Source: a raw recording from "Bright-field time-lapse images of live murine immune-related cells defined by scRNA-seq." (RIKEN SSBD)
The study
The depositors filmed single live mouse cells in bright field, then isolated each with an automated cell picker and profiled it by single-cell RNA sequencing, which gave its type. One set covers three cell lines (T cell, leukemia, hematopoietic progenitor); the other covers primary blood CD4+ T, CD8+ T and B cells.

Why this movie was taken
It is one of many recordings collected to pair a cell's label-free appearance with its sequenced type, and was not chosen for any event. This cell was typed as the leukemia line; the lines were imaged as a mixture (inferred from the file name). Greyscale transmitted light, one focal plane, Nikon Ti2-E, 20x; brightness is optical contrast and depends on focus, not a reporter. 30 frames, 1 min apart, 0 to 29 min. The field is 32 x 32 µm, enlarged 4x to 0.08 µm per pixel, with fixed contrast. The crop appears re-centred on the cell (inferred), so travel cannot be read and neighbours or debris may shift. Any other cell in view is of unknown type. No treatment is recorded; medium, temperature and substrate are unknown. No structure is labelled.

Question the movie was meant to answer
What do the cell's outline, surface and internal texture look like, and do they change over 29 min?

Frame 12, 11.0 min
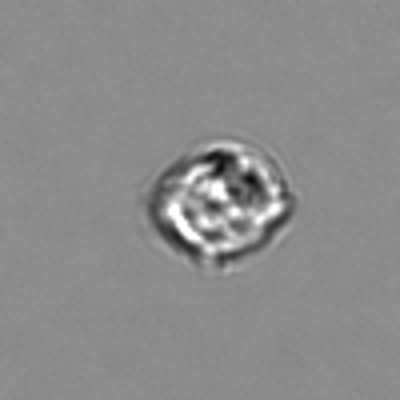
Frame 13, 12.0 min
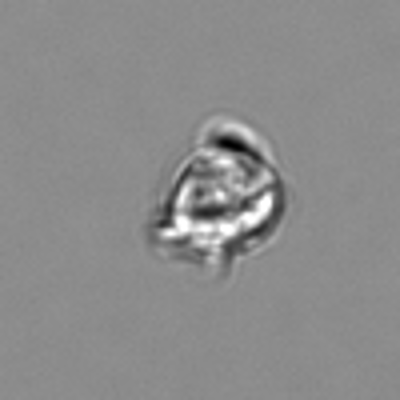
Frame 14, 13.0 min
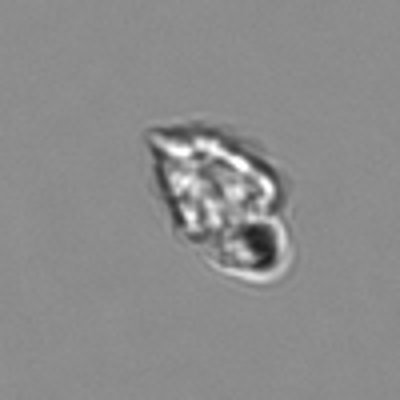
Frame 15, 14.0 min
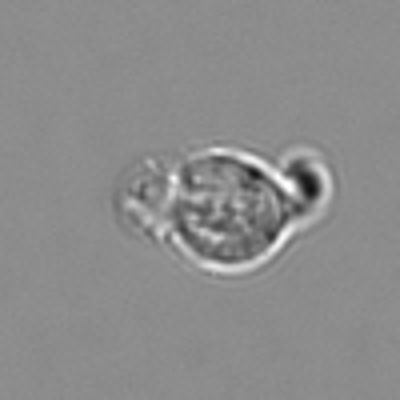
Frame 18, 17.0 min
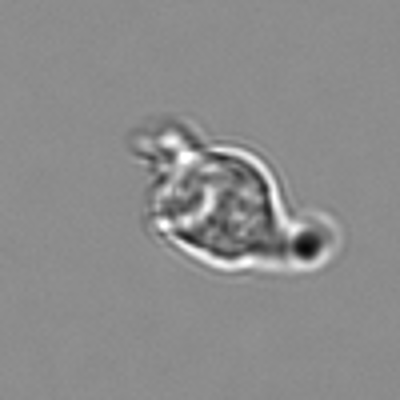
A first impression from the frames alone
The body and its held rear show opposite edge contrast in the same frame, as if the body lifts or tips up while the tail stays on the dish. At 11-13, 18 and 20-21 min much of the body is dark outside and bright inside, the reverse of its usual edge. In the same frames the membrane beside the knob keeps its usual bright outer rim, most clearly at 12, 13 and 20 min. A focus change for the whole field should alter both, so the two parts probably lie at different heights. The reversals cluster in the minutes when the rear is held or the body crosses over it, and at 18 min the far front is also blurred. Inference: the body loses contact with the dish and tilts or swings about an adherent tail, then settles, with the usual contrast back by 14 min. The crossings over the rear may then be three-dimensional swinging, partly passive, rather than crawling on the dish. Different thickness or refractive index in the two parts is the main alternative.

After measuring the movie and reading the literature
A leukemia cell's body may rise above its tail
In 7 of 30 frames a crawling mouse leukemia cell's body flips its bright-field edge contrast while the outline near its tail knob mostly does not; in 2 of those 7 the tail's focus is unchanged, suggesting the body's mid-height rose, but whether it left the dish or just thickened cannot be told.

Contact with the dish, a focus series and neighbouring cells are all missing here, so whether this leukemia cell leaves its dish cannot be tested. What can be tested is whether its body and tail really show opposite edge contrast, and whether a shift of focus is enough to explain it.

The observation holds. In 7 of 30 frames (11-13 and 18-21 min) 61-73% of the outline is dark outside, against 5-43% in the other 23. The outline near the rear knob stays wholly bright in 4 of these 7; in the other 3 the knob is hidden or overlaps the body. A dark front alone is ordinary: the farthest quarter of the outline is dark in 8 of 23 ordinary frames. What sets the 7 apart is reversal of the body itself.

The reader's argument needs correcting. In a wave-optics model, a body and a lower, smaller knob both resting on the dish can show opposite signs in one image. The sign contrast alone does not prove lifting.

The knob serves as a focus gauge. In the model, a focus drop that flips a resting body also sharpens the knob. At 12 and 18 min, 2 of the 7 frames, the knob is unchanged, which favours a real rise of the body's mid-height. At 19 min it is sharper, so focus or tail moved; the other 4 frames cannot be judged.

At 18 min the side edges run from bright by the knob to strongly dark towards the front. A 15-degree tilt gives this pattern, and flat or evenly lifted cells do not. But a resting cell that thickens towards its front gives it too, and the overall correlation of sign with distance at 18 min is not unusual. The largest projected area of the movie, at 18 min, argues against strong thickening (inference). At 11, 12 and 21 min the area is small, so rounding is plausible there.

Whole-body reversal was absent from 5 other movies; 1 of 5, another leukemia cell, shows a partial form. Single-plane frames with no averaging and a steady background cannot produce a local inversion, but the tight crop hides any shared focus change.

Seen: local contrast reversal. Inferred: a change in mid-height in two frames. Untested: lift-off, adhesion of the tail, passive swinging. The nearest opened paper already describes T lymphocytes with front detached and rear attached. What remains new is at most a possible label-free instance in one mouse leukemia cell.

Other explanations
1) Rounding or front thickening of a cell still attached. For: resting wedge models change sign from rear to front (5-13 um at focus 3-5; 6-10 um at focus 3-4); projected area is lower in reversed frames (median 122 vs 143 um2, p=0.035, frames not independent). Against: 18 min has the largest area; it needs a front-thick shape arising and vanishing within a minute or two. About 35%.
2) Whole-field focus drop with a resting cell. For: a resting body and lower, smaller knob show opposite signs in one image over about 2-3 um of focus, so the reader's argument that focus should alter both is wrong as stated; knob changed at 19 min. Against: knob unchanged at 12 and 18 min. About 15% for 12 and 18 min, about 40% for 19-21 min.
3) Refractive-index difference between tail and body without height change. Against: the same body flips and returns. About 10%.
4) Processing. Single focal plane, no projection or averaging; fixed contrast; background mean 139.1-140.7, SD 1.31-1.45 throughout. Enlargement and re-centring cannot invert an edge on one part of a cell only (inference). But the crop hides neighbours, which is why a focus shift cannot be excluded. Under 2% as the direct cause.
Percentages overlap because frames may differ in cause.

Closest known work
Nearest: PMC8058417 (opened): human effector T lymphocytes on VCAM-1/ICAM-1, described as bistable between front attached with rear detached, and front detached with rear attached. Same: a rear-held leukocyte with a detached front is established. Differs: primary human T cells, defined ligands, flow, adhesion probed. Left as new: only a possible, unproven label-free instance in one mouse leukemia cell.
PMC13694715 (opened): GPR84-deficient neutrophils tethered by long uropods at vessel walls, some undulating before detachment. Differs: in vivo, mutant.
PMC9763939 (opened): amoeboid leukemic B cells; ROCK inhibition gives elongated adherent cells, likely from failed tail release. Differs: human lines, drug; passages read do not describe lifting.
PMC3928359 (opened): bright-field responses of phase objects; debris passes from mainly bright to mainly dark on defocus. Optical basis only.
PMC11520405 (not opened, abstract): migrating immune cells inevitably leave focus in label-free time-lapse.

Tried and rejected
Low-threshold edge sign picks up thin diffraction fringes in other movies (plate13_83 read 0.17-0.62), so it was repeated with a stricter threshold. The knob ring as focus gauge is unusable at 11, 13, 20 and 21 min. Small projected area as a sign of upright posture was dropped because 18 min goes the other way. Opposite signs as proof of lifting was rejected by simulation. The 18-min gradient as proof of tilt was rejected by the wedge simulation and by the whole-outline correlation, which is not unusual at 18 min. Knob displacement on the dish cannot be measured because the crop is re-centred. Searches for contact or side-view studies found no match.

